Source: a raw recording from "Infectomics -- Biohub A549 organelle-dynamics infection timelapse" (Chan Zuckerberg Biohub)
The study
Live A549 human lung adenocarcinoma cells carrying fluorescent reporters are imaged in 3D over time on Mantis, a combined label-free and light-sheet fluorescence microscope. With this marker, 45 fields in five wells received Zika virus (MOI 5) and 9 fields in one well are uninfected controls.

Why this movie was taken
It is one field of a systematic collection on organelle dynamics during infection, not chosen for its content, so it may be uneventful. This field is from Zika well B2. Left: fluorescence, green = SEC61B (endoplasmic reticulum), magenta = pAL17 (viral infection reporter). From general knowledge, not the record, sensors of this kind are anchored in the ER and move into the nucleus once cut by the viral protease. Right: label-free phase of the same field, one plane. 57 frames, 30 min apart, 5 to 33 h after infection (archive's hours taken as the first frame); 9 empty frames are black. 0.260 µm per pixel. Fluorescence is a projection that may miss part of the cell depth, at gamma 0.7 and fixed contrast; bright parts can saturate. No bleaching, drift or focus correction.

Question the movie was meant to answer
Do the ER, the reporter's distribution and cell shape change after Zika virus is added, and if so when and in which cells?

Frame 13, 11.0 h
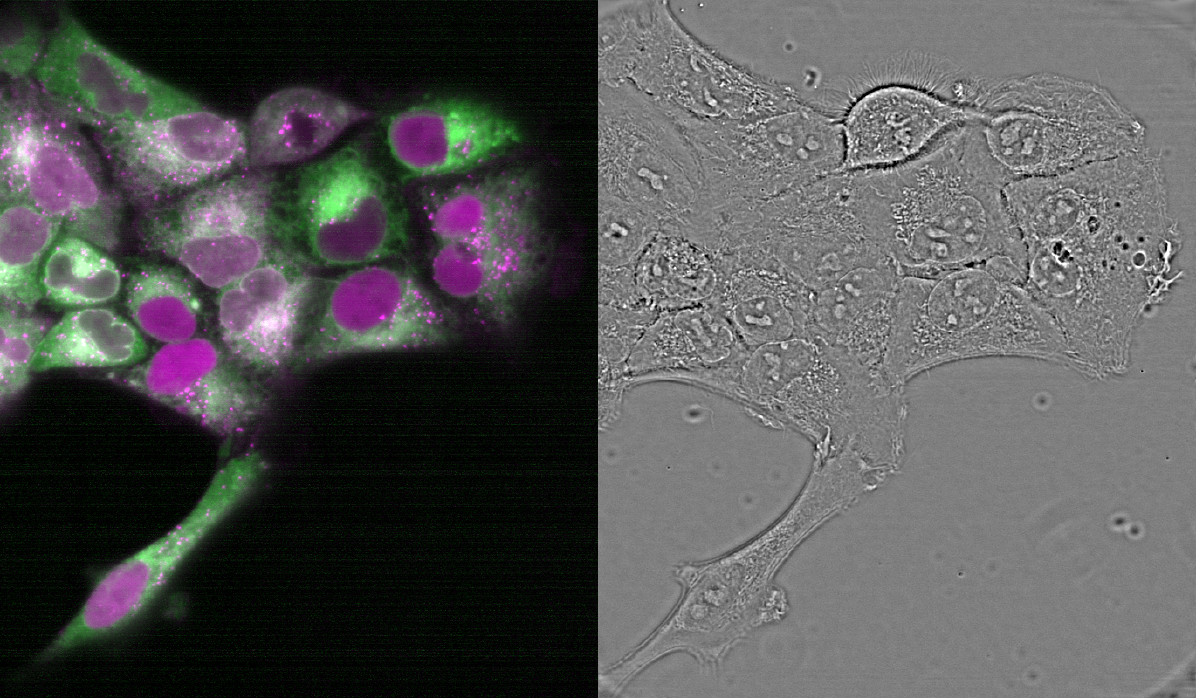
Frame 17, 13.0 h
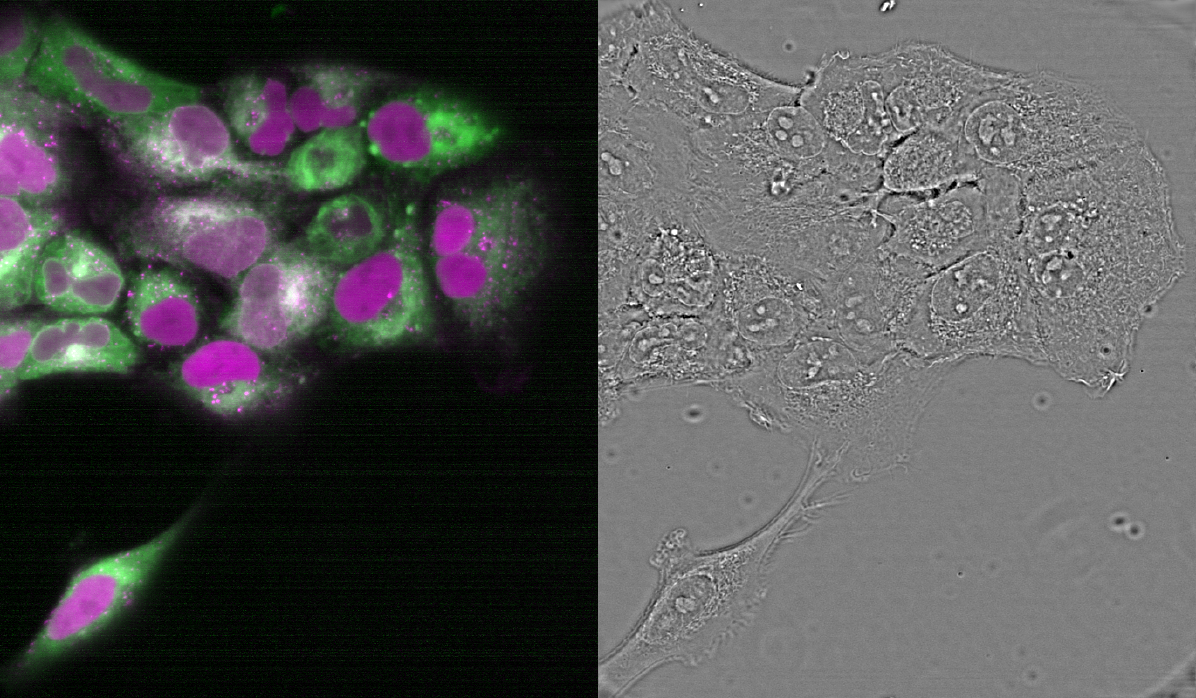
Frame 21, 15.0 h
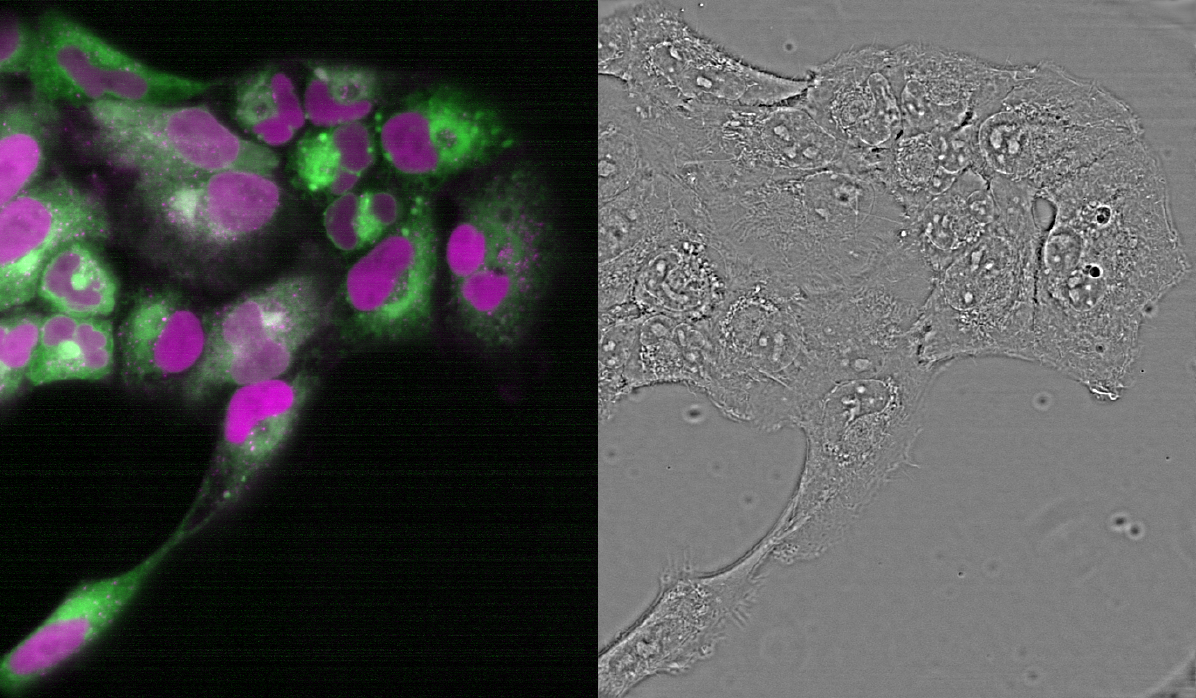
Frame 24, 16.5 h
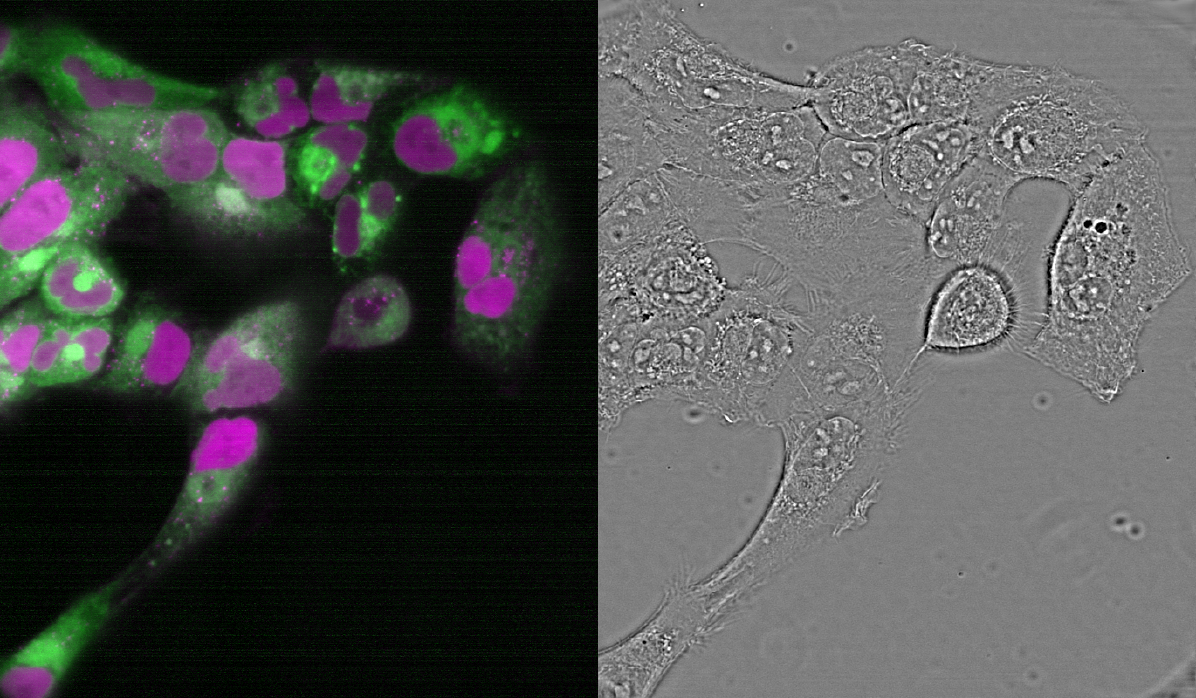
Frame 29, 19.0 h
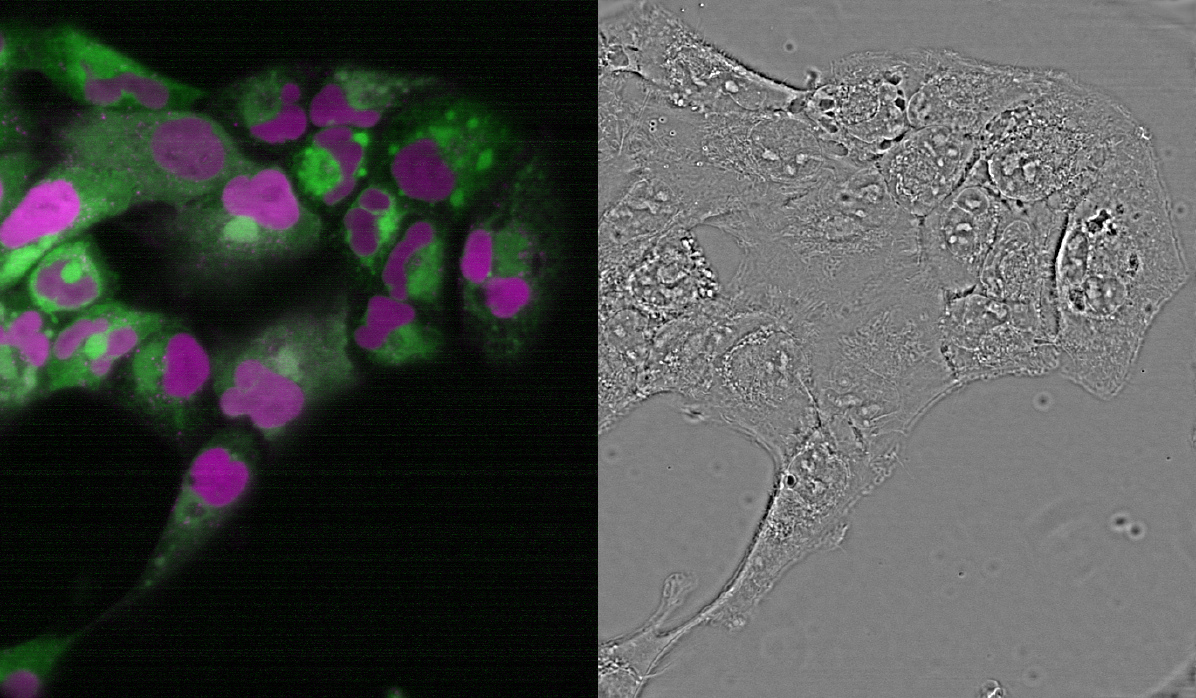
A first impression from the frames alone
The order of ER gathering and reporter release is reversed between neighbouring cells. Frames: in the lower inner cell a compact spot rich in both SEC61B and pAL17 stands out by 12.0 to 13.0 h, while its nucleus stays pale until a clear gain around 20 to 22.5 h. In the upper central cell, ER also gathers before the nucleus brightens. In the lower-edge cells the nuclei are bright by 10.5 to 11.0 h, but dense ER beside them is obvious only from about 14.5 to 15 h. Inference: reporter release and ER remodelling may be separately controlled, or membrane may gather before the protease can reach the sensor, perhaps because uncut reporter is held in the mass. Ordinary juxtanuclear ER and unequal reporter level could mimic this.

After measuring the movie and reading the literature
Viral reporter and ER clump timing varies by cell
In one film of Zika-infected lung cells, the gap between clumping of the endoplasmic reticulum and arrival of a viral reporter in the nucleus differed between four tracked neighbours, and its apparent reversal shrank to roughly 0 to 3 hours each way once overlying membrane and slow rises were taken into account.

The question was whether Zika-infected neighbours go through two steps in opposite order: gathering of ER beside the nucleus, and release of an ER-anchored viral reporter into it.

What is missing comes first. There is no viral protein staining and no depth information, only four fitted cells in this movie and four in one other, so mechanism is untested.

The broad picture holds. Bright compact SEC61B maxima per frame rise several-fold in 4 of 4 Zika movies and in 0 of 2 uninfected ones. Reporter half-times run from 9.5 h (A) and 10.3 h (B) at the lower edge to 15.5 h in upper central cell D and 19.3 h in lower inner cell C. C forms a spot holding both markers by 13.5 h while its nucleus looks pale.

The reversal is smaller than it looks. The projection lays about five times more SEC61B over the nuclei of C and D than of the edge cells, whitening them and hiding early reporter. After correction, C's nuclear signal starts rising at about 11.2 h and reporter in its dense ER starts falling at about 11.5 h, while the spot sharpens between 10 and 13.5 h. What is late in C is completion. In the edge cells ER is half-way gathered near 12 h, about two hours after release, not at 14.5-15 h.

Some evidence goes against this smoothing. By half-time, D gathers ER three hours before release, while A and B release first, with non-overlapping intervals: 3 of the 3 cells with a usable fit keep opposite signs. D's lead is uncertain, because one misfocused frame pulls its release onset late and a first release step appears at 10.5 h. In A, reporter loss from dense ER is half complete only at 14.0 h, which disagrees with its nuclear rise. In B3, 2 of 4 cells released hours before any compact mass, 2 changed both at about the same time, and none showed a long ER-first lead.

The best reading is one infection programme with variable rate and lag, exaggerated by thick cells in projection and perhaps by a larger reporter pool. A real change of order stays possible, and protease-dead Zika NS3 can build an ER-recruiting compartment (PMC13517270). Trapping of uncut reporter is not favoured, because the spot loses reporter as it sharpens, although early saturation limits that test. The earliest spot in C could be ordinary dense ER, since strong maxima also occur in controls.

The nearest paper, PMC9640912, correlates nuclear reporter with perinuclear ER in live dengue-infected cells; PMC10754076 films Zika ER masses. Only the per-cell lag is left as new, on few cells. Three-dimensional onset fits in many cells, with NS3 and dsRNA staining, would decide.

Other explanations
1. Order truly varies and the two steps are separately controlled. For: D against A and B (half-times), S and R, and protease-dead NS3 still assembling an ER-recruiting compartment (PMC13517270). Against: D's lead rests on a noisy density ratio and a release onset pulled by one bad frame; near-coincidence in K, L, P; few cells. About 0.3 for a real change of order; a variable lag alone is better supported. Separate control was not tested.

2. Uncut reporter is held or shielded in the mass. For: the C spot is rich in pAL17 and loses it slowly (ratio 1.15 at 12.5 h, 0.45 at 22 h). Against: the ratio falls as the spot sharpens; saturation before 13 h limits this. About 0.1.

3. C's earliest spot is ordinary dense ER beside the nucleus. For: a dense patch at 7-10 h, and maxima above 1.8 also occur in controls, at early rates equal to or above Zika fields. Against: it persists and sharpens. About 0.2 for the early spot.

4. Focus or projection alone. Explains much of the pale nucleus, not the fall in pAL17/SEC61B. About 0.1.

5. Unequal reporter level: early dense-ER pAL17 0.94 (C) and 0.66 (D) against 0.55 (A) and 0.51 (B). A larger pool could slow fractional release; not excluded.

These are not all mutually exclusive.

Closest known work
Nearest: PMC9640912 (opened), FlavER reporter in DENV-infected U2OS. Same: live single-cell protease-released nuclear reporter beside an ER marker; nuclear signal from about 8 h; perinuclear ER intensity correlates positively with it (Fig. 8 by caption, 14 infected cells). Differs: DENV, lumenal ER marker; no per-cell order of onset in the passages read. Left as new: only the per-cell lag, in a handful of cells.

PMC10754076 (opened): live superresolution of ZIKV-infected HeLa; ER clusters grow, merge and converge beside the nucleus and contain NS3; rising from 16 h. No protease reporter in the passages read.

PMC13517270 (opened): ZIKV NS3 alone builds an ER-recruiting compartment and protease-dead S135A still does. Fixed cells, overexpression.

PMC5850402 (opened in passages): ZIKV NS4B-NS5-NLS-GFP in live A549, nuclear entry in single cells; the passages read do not time ER remodelling.

PMC12336820 (opened in passages): cleavage timing depends on the recognition sequence; nuclear entry at about 12 h in one test. Reporter onset is partly a property of the sensor.

PMC11915877 (abstract only): JEV NS1 concentrates ER beside the nucleus.

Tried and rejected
Raw nuclear pAL17 and nuclear/cytoplasmic ratio: ER overlies C and D nuclei, and neighbours enter the masks (spikes). Replaced by ER-corrected signal and pAL17/SEC61B.

ER density ratio: usable in A, B and D (noisy; D also has high values at 7-7.5 h), misleading in C, failed in P, Q, S.

Local spot contrast: works for C's spot, but barely moves in A and B (1.16 to about 1.4 and 1.26 to about 1.4), so it cannot time their large masses.

Broken-line onsets: A and B sit at the window edge (7.5 h) for release; C and D at the edge (10.0 h) for ER. These are limits rather than times, and the bootstrap ranges there are too narrow to trust. In A and B the point estimates put ER 0.5 and 1.6 h after release.

Control nuclei judged by eye only. K, L, P, Q, R, S ER times by eye. The D misfocused frame was not removed and refitted.

